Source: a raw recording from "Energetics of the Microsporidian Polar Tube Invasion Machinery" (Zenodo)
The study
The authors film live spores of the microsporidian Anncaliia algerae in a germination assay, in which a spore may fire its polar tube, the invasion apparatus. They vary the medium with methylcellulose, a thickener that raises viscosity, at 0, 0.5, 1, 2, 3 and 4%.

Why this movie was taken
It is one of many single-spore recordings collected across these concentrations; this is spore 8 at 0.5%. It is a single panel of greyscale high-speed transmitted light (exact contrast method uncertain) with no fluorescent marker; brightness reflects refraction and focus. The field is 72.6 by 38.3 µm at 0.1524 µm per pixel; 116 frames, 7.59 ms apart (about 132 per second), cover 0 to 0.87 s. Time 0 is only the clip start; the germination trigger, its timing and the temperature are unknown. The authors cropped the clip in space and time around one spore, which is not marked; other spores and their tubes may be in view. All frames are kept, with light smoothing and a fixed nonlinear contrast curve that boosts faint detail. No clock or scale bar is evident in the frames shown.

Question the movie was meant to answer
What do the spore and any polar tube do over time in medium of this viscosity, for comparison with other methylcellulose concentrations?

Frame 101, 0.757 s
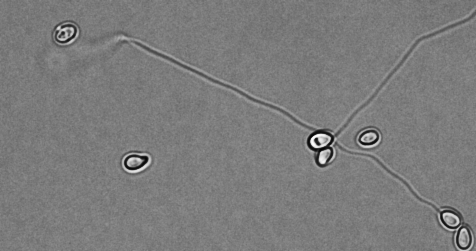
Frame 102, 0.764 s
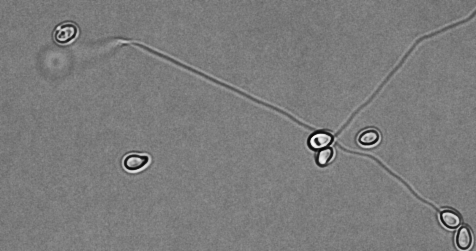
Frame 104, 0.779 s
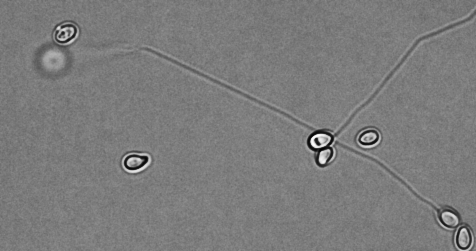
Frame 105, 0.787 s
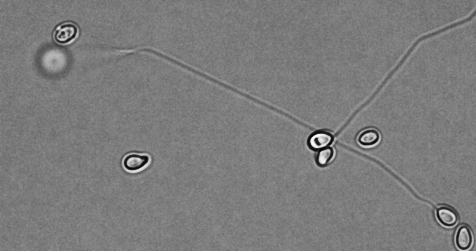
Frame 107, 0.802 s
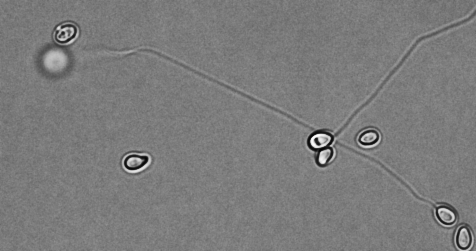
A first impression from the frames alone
The fired tube loses about half its contrast while the droplet forms. The frames show the fired tube fading near its spore and far from it from about 0.764 s, while the older tube in the same field keeps its contrast. A lamp or global focus change would affect both tubes. In another microsporidian, empty tubes are known to be narrower than filled ones. Inference: the tube empties and narrows along its length within about 0.1 s, so label-free contrast could time cargo transit. The earlier comparison with sister recordings (fading when a droplet forms, none when it does not) supports this.

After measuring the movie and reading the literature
Parasite's injection tube abruptly fades as cargo emerges
In all three recordings where a blob of parasite cell material appeared at the end of a fired injection tube, the measured parts of the tube lost roughly half or more of their optical contrast within about a twentieth of a second, which would fit a stretched tube emptying and shrinking, though that cause is untested.

Three tests that the mechanism needs cannot be run on these files: labelled cargo, a through-focus stack during discharge, and a resolved tube width. One that could be run, whether the order of fading repeats, came out against my first reading.

A microsporidian fires a hollow tube, then expels its cell contents as a droplet at the tip. The fade the first reader saw is real. In the main movie contrast fell to 0.34-0.46 on the tip side of the central pair and about 0.55-0.58 on the spore side, against earlier scatter of 0.01-0.03, while the older tube stayed at 0.98-1.01. Most of it took about 50 ms, during droplet growth.

An abrupt fade accompanied the droplet in 3 of 3 droplet movies and was absent in 3 of 3 movies with no droplet seen. These are six tubes. One of the latter faded slowly by about a third with changing focus.

The order does not repeat. In the main movie the tip side leads by about 10 ms, though the block nearest the spore fades before its neighbours. In 1% spore 8 fading runs from spore to tip, about 34 um in 33 ms; in 0.5% spore 3 it runs weakly the same way. A trailing cargo edge is therefore not excluded, and neither is a deflation whose order depends on anchoring or straightening. Using the fade to time cargo transit remains untested.

What is seen is a contrast loss. That the tube empties, narrows or dilutes is inference. The image width did not change, as expected below resolution, but this gives no support. Defocus is the serious rival: it produced losses of the same size in the same tube and in spore 6, with profile correlations often 0.9 or more, and the tubes straighten as they fade. Unchanged neighbours and the same direction of loss in tubes of opposite starting contrast make it less likely as the main cause.

Could processing have made this? Smoothing and the fixed asinh curve act equally on all frames and on the older tube, so they cannot create the drop, but they distort its size. Tracing errors did occur in the 1% movie and were redone. Clips were cropped and chosen by the authors, and I opened five of them, so 3 of 3 is not a rate.

The source paper uses these experiments for length and speed; I found no mention of fading. The nearest paper, PMC10931468, already proposes that the tube stretches with cargo and contracts after ejection; PMC10865828 agrees in another species. What is left is a live, label-free drop timed to the droplet in A. algerae: a modest new case of a known kind.

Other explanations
1) Defocus as the tube straightens and shifts in depth: about 20% as main cause, likely a contributor. For: projected contrast of the same tube reached 0.3-0.5 at frames 68-72 and 0.4-0.5 in spore 6 through focus; the main droplet is out of focus; all three tubes move or straighten during the fade. Against: older tube and reference spores unchanged; the loss is downward in three movies starting dark-cored or bright-cored; profile shape is mostly kept (0.94-0.99), but defocused profiles also correlate 0.9 or more, so shape is not decisive. 2) Trailing edge of cargo passing from spore to tip (a form of emptying): about 20%. Against: main movie has the tip side earlier. For: in 1% spore 8 half-fall goes 186.3, 187.8, 188.0, 189.0, 190.8 from spore to tip, about 34 um in 33 ms; in 0.5% spore 3, 160.8 (SD 0.9), 161.0, 161.7. Each site fades over several frames, so no sharp edge is seen, and straightening may mimic the order. 3) Dilution without narrowing: not separable here. 4) Lamp, global focus or display artefact: below 1%. The older tube's core (about -21 to -29) lies between the fired tube's earlier and later levels, so absolute contrast cannot say full or empty.

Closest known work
Nearest: PMC10931468 (opened), Vairimorpha necatrix cryo-ET: filled tubes >120 nm, empty <120 nm, wall proposed to stretch with cargo and contract after ejection; tube shortens after emergence. Same proposed mechanism; different species, static snapshots, live light microscopy used for length. PMC10865828 (opened): Nosema bombycis cryo-EM, 80-110 nm without vesicles, 120-205 nm with; called elastic; static. PMC7526891 (opened): A. algerae live imaging, static phase then expulsion, tube 3% shorter at 3 s in A. algerae, 24% in E. hellem; no contrast time course in passages read. PMC10942582 (opened): source; no fading found. PMC10381864 (opened): review, tube stretches from 100 to 600 nm. Frixione 1992 not found in my search. What is left as new: an abrupt label-free contrast drop in living A. algerae, timed with the droplet, in 3 of 3 droplet tubes.

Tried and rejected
A common order of fading: I first read the main movie as near-simultaneous or tip-first and as excluding a spore-to-tip edge; the test in the other two droplet movies went against generalising this, so it is withdrawn. Global illumination change: excluded. Visible narrowing: not found. Classifying tubes as full or empty by absolute contrast: fails, older tube intermediate. First traces in the 1% movie: distal followed the wrong structure and proximal failed late, redone on the bright core. Profile shape as proof against defocus: not decisive. Not possible here: through-focus stack during discharge, labelled cargo, unprocessed data, resolved tube width, droplet volume of the out-of-focus main droplet.

